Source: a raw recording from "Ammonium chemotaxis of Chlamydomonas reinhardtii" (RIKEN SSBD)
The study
Swimming green algae in ammonium-free liquid about 2 mm deep lie in a 100 mm dish between two 20 mm agarose blocks, normally one with 21 mM NH4Cl and one without, so that a gradient develops by diffusion. Wild-type strains, motility, phototaxis and ammonium-transport mutants and AGG1 transgenic lines were compared.

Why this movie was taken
It is one of three similar low-density series of strain CC-124 (agg1-), 10^5 cells/ml, kept dark between photos. Colour photos from above show four dishes (2 by 2). Every dish has a block at the bottom; the second is at the top (both left dishes), left (upper right) or right (lower right). The bottom block is inferred to be ammonium-free and the other the source, but this is not marked; one left dish might be a no-ammonium control. Green is algal pigment and reflects local cell density, through movement or growth; single cells are not resolved. Frames 1, 2, 3, 5 and 9 are at 0 (setup), 2.8, 5.4, 11.2 and 23.6 h; the others are black (no photo). About 240 µm/pixel (estimated). Dishes were cropped, rescaled and tiled, so small shifts remain; exposure, tint and glare vary.

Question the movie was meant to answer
Does the distribution of low-density cells change over about 24 h, and does it relate to the position of either block?

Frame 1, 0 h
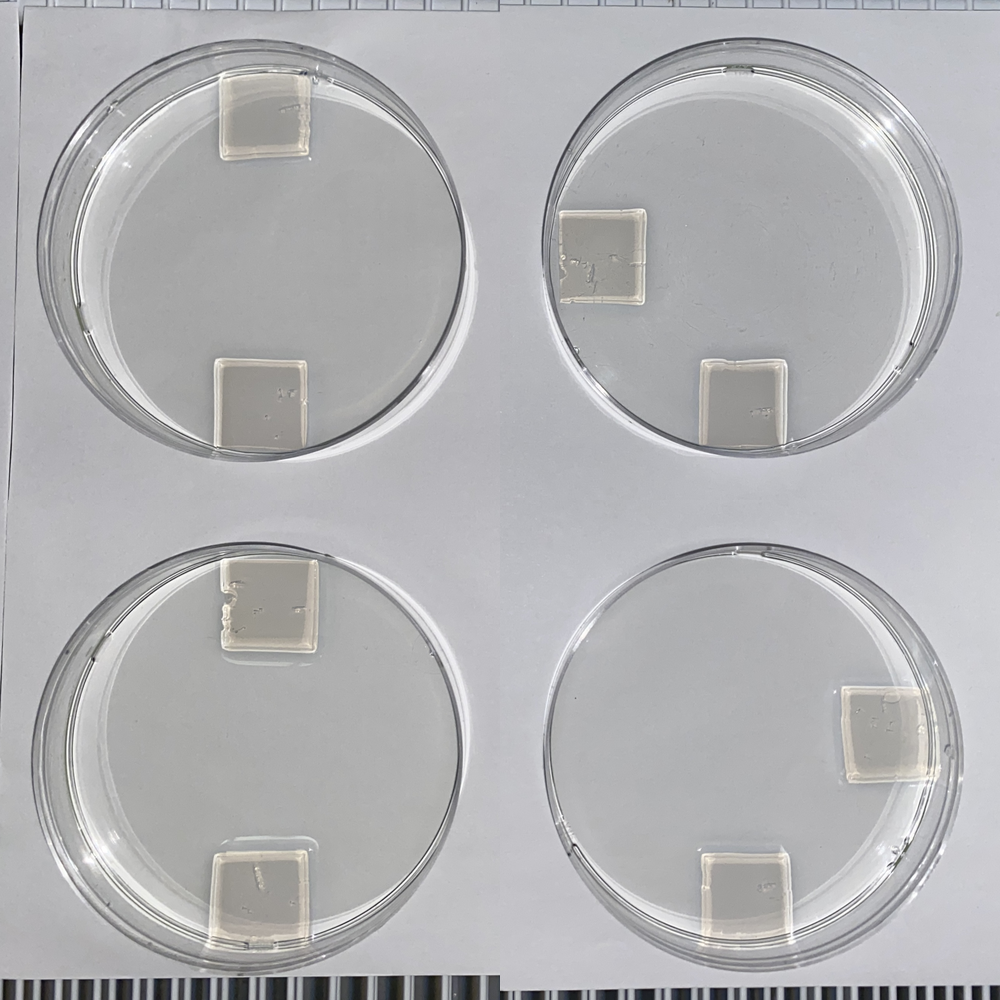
Each dish holds a thin layer of *Chlamydomonas reinhardtii*, single green algae about 10 µm across that pull themselves through water with two beating flagella, typically at around 100 µm/s. Ammonium is their preferred nitrogen source, taken up through AMT-family transporters, and vegetative cells are known from other work to move toward it. CC-124 carries the agg1- allele, which alters its phototactic behaviour, so darkness between photos limits the role of light in steering the cells.

Ammonium should leave the source block by diffusion, spreading only millimetres in the first hours and roughly 2 cm in a day, so cells near that block would meet a steep gradient long before those across the dish. The two blocks face each other in the left dishes and sit about a quarter-turn apart in the right ones, which helps separate attraction to a block from a fixed directional bias such as light or tilt.

At setup, the cells appear evenly dispersed: the liquid is uniformly pale in all four dishes, with no green band or patch beside any block. At 10^5 cells/ml in about 2 mm of water, chlorophyll is too dilute to see, so modest unevenness could go undetected. Only substantial accumulation or growth would become visible.

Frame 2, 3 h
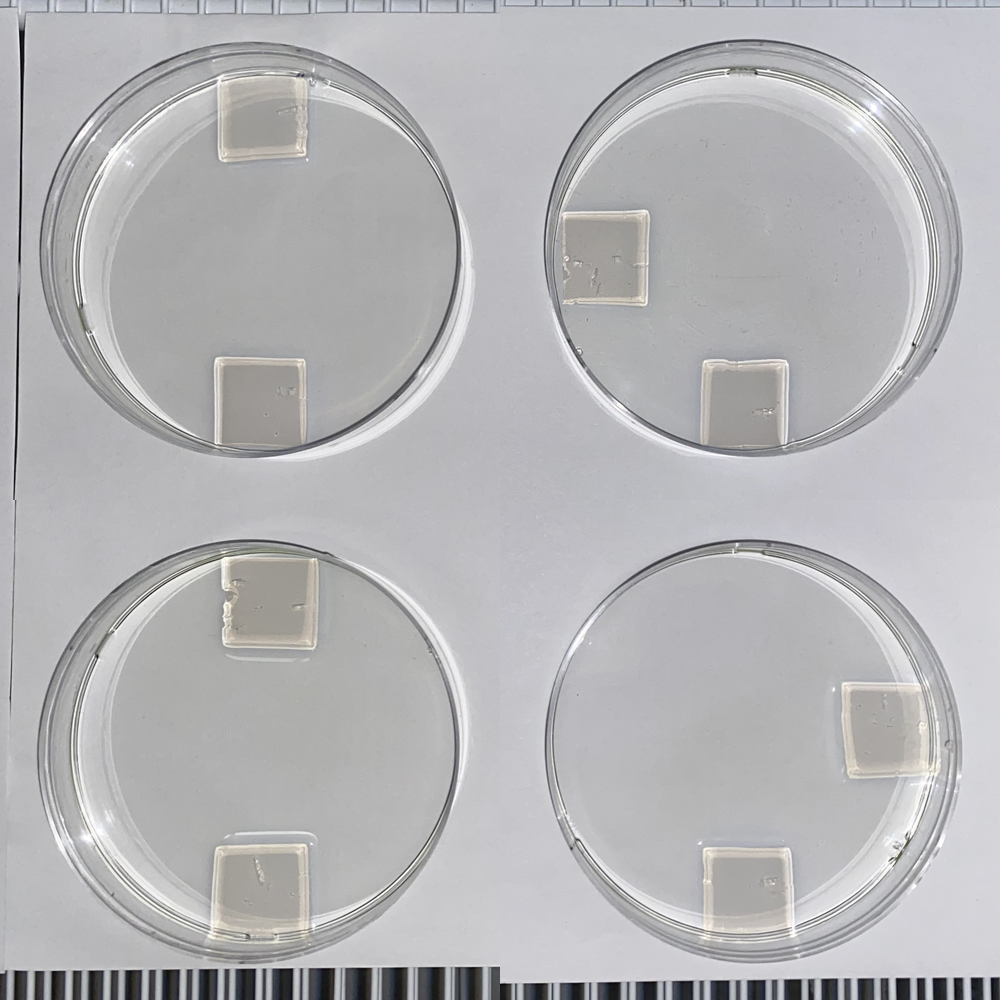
The cells are probably already redistributing in the open liquid of both right-hand dishes. Faint pigment now spreads between and in front of the two blocks, while the liquid on the far side has become paler. The liquid was even at setup, the two dishes mirror each other as their blocks do, and the upper-left dish stays even, so cell movement is likelier than tint or glare. Under 3 h also allows little division. Random swimming alone could carry cells several centimetres in this time, whereas ammonium has probably spread only about 6 mm by diffusion, so the shift reaches farther than a diffusive gradient alone readily explains. Liquid flow may contribute, and cells may avoid the brighter or warmer side of a dish, which nothing here tests.

In the lower-left dish some cells may be collecting at the wall: a thin green trace now follows the rim behind the upper block, where none was evident at setup. It fits attraction to that block if it is the source, but swimmers also collect at walls and in the meniscus, where light passes through more cells. No deposit is convincing at any other block, so this is a tentative first sign and does not yet establish chemotaxis.

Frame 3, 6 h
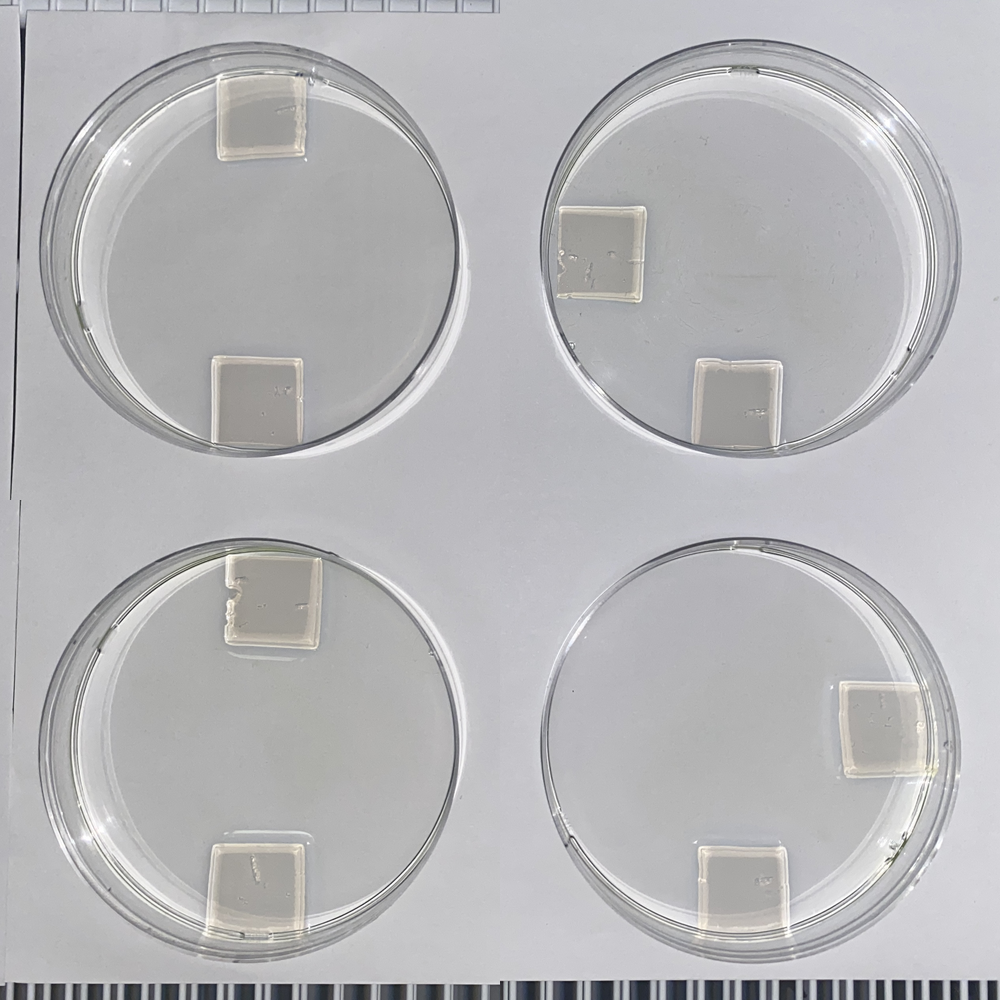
Cells appear to be building up further at the wall beside the upper block of the lower-left dish, where the rim trace is now a little greener and easier to see. Its persistence in the same place makes pigment more likely than a passing tint, and swimming remains the better explanation: about 5 h without much nitrogen, in the dark, should allow little division. Cells reaching the narrow gap between block and wall would probably meet high ammonium if this is the source, but could also simply be retained there.

In the lower-right dish a first small green spot marks the corner where the side block meets the wall, on the side toward the other block. The dark mark farther along that wall sits at a moulded feature of the dish that was present at setup, so it is not good evidence for cells.

In both right-hand dishes the faint pigment in open liquid holds nearly the same pattern as before, denser between and in front of the blocks and paler on the far side. A pattern that lasts for hours is unlikely to be glare and suggests that swimming or slow flow keeps the cells there. The upper-left dish still shows no accumulation, and no band has formed along a block face, so a consistent response to the source is not yet shown.

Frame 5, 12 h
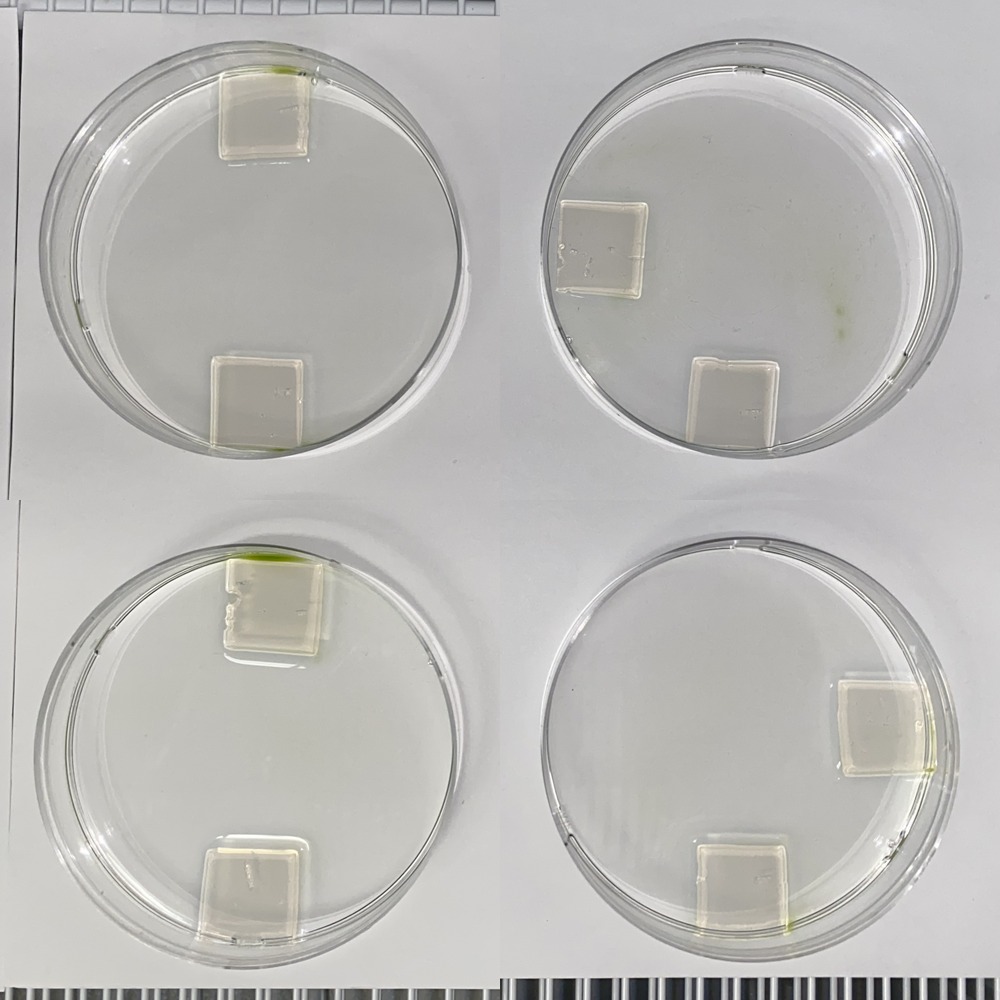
The cells have now concentrated strongly at the upper block of the lower-left dish, where the earlier rim trace has become a dense green strip between block and wall, with no clear match at the opposite block. Recruitment could suffice: the dish should hold somewhat over a million cells, and a fraction of them packed into so small a volume would look green. Growth may contribute but is not required, so attraction to ammonium plus retention in the gap is plausible.

The other dishes argue against a simple one-source response. Cells collect at the wall behind both blocks in the upper-left dish, more at the upper one, and in the lower-right dish at the wall by both blocks, including the corners that face each other. Agarose–wall crevices may therefore trap swimmers regardless of ammonium. In the upper-right dish no block has a clear deposit; the faint pigment in open liquid has drawn into an arc that ends in a smear with two denser spots about 5 mm apart. These lie nearly 5 cm from the side block but less than 2 cm from the bottom one, whereas ammonium from the side block should typically have diffused only about 13 mm. Flow, settling or self-driven clumping (bioconvection) seems likelier there.

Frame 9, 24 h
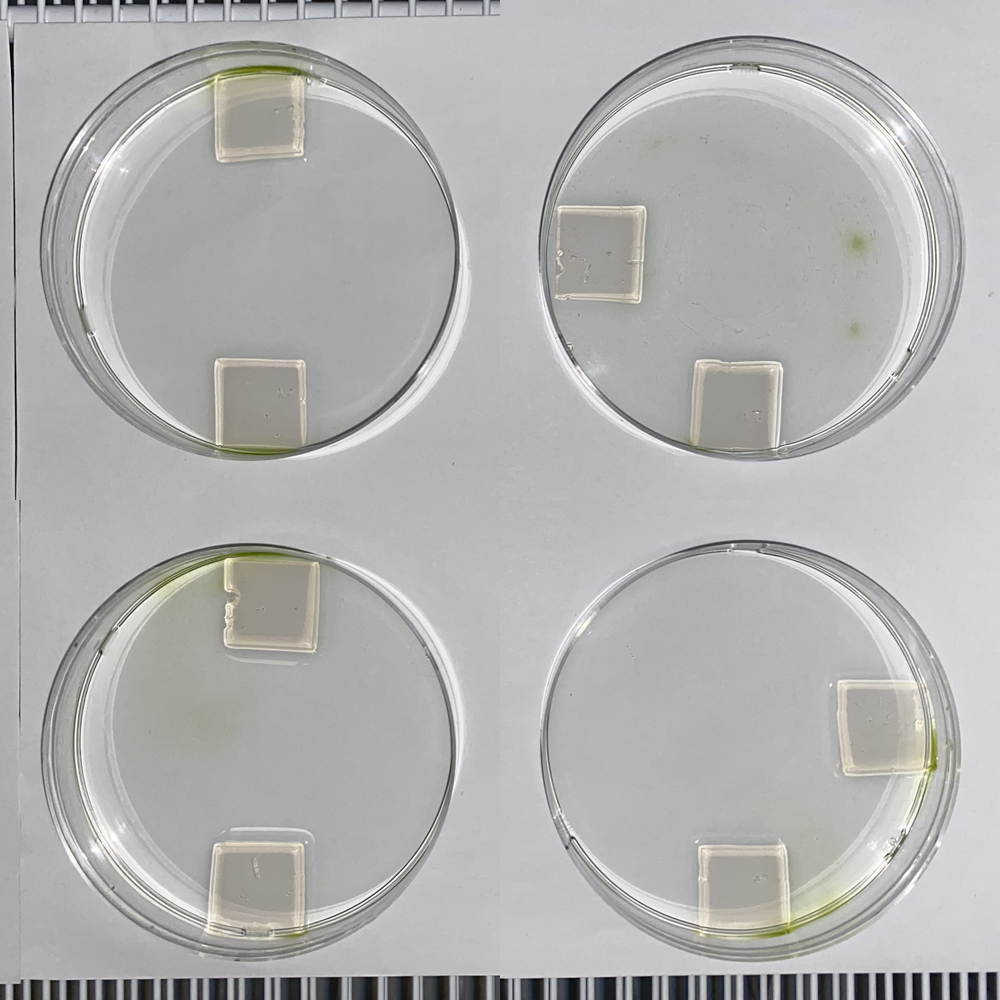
Cells have gathered further at the wall beside blocks in most places, while in the lower-left dish they have also spread away from their first site. The upper-left strips thicken behind both blocks, still more at the upper one. In the lower-right dish two separate deposits have grown: one behind the side block, and a larger one at the bottom block that runs about 2 cm along the wall toward its neighbour, leaving the middle of that wall clear. So the presumed ammonium-free block there holds more cells than the presumed source.

In the lower-left dish, the strip behind the upper block is somewhat paler, but pigment now extends along the neighbouring wall, and a faint plume leads to a diffuse cloud in open liquid, nearly 2 cm from the block. A small new deposit also sits at the corner of the opposite block. The gap therefore was probably not a permanent trap: cells probably swam or were carried out, perhaps as ammonium spread and the local gradient weakened. Bioconvection, or stirring when the dish was handled, could also form the cloud.

In the upper-right dish the cells form two compact patches about 2 cm apart and 5 cm from the side block, with the nearer one about 2 cm from the bottom block, where a slight deposit also appears at the wall. Attraction to the side block does not explain them. Some growth is possible by now.

Low-density cells clearly redistribute over 24 h, often to walls near blocks, but these dishes do not establish consistent attraction to the presumed source.

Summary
*Chlamydomonas* cells swim with two flagella and can redistribute over centimetres in hours. Ammonium, their preferred nitrogen source, should diffuse only about 2 cm in a day, so any gradient should begin near the source block. Vegetative cells are attracted to ammonium, and losing that response takes blue light as well as nitrogen starvation (PMC4844308), so cells kept dark probably remain responsive. At 0 h the cells were too dilute to see. By 2.8 h faint pigment lay between and in front of the blocks in both right-hand dishes, with the far side paler, and this pattern held at 5.4 h. A thin trace also formed at the wall behind the upper block of the lower-left dish, and at 5.4 h a spot appeared at the side block of the lower-right dish.

By 11.2 h the cells formed a dense strip in that lower-left gap, weaker wall deposits by both blocks in the upper-left and lower-right dishes, and open-liquid patches in the upper-right dish. By 23.6 h the upper-left and lower-right deposits had grown at both blocks, and lower-left cells had spread along the wall and into a cloud. The early timing favours movement for the first changes; growth may add to the later ones. Local attraction, retention in crevices and liquid flow probably all contributed.

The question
Yes for a change in distribution: cells go from visually even at 0 h to faintly uneven at 2.8 and 5.4 h and strongly patchy at 11.2 and 23.6 h. The relation to blocks is real but only partly selective. The lower-left dish best fits attraction to the presumed source. However, the upper-left dish has cells behind both blocks, the lower-right dish ends with more at the presumed ammonium-free block, and the upper-right dish has its main patches about 5 cm from the side block.

The two sister series suggest that the right-hand dishes here are the exceptions. Across all three series, the wall by the top or side block holds more dense green than the wall by the bottom block in 10 of 12 dishes at about 24 h, whether that block is at the top, left or right. This favours a bias toward the presumed source over a fixed directional bias. The upper-left dish is the most evenly shared of the two left-hand dishes in every series, so it may be the no-ammonium control, although the top block still leads there. Block contents are unmarked, so ammonium chemotaxis is supported but not established.

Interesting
1. Dense deposits form behind blocks, against the wall, rather than along the faces toward open liquid. The gap may retain ammonium, shelter cells from flow or trap swimmers at the meniscus. The pattern is fairly certain; its cause is not. Blank blocks, blocks set away from the wall and immotile cells would separate these.

2. The lower-left strip pales somewhat between 11.2 and 23.6 h as pigment spreads along the wall and a cloud appears about 1.7 cm from the block. Cells may leave as the gradient flattens, or handling may have stirred them out. Confidence is moderate that they redistributed, low on why. Undisturbed infrared time-lapse with local ammonium measurements would help.

3. In the upper-right dish, faint open-liquid pigment at 2.8 h sharpens into an arc with two spots 5 mm apart at 11.2 h and two patches about 2 cm apart at 23.6 h. Neither sister series shows such compact patches at that stage; their cells gather by the side block. Bioconvection could maintain them, or cells may have settled and grown, or the side block here may have supplied little ammonium. The change is clear, the mechanism a guess. Side-view imaging, tracer beads and cell counts would test it.

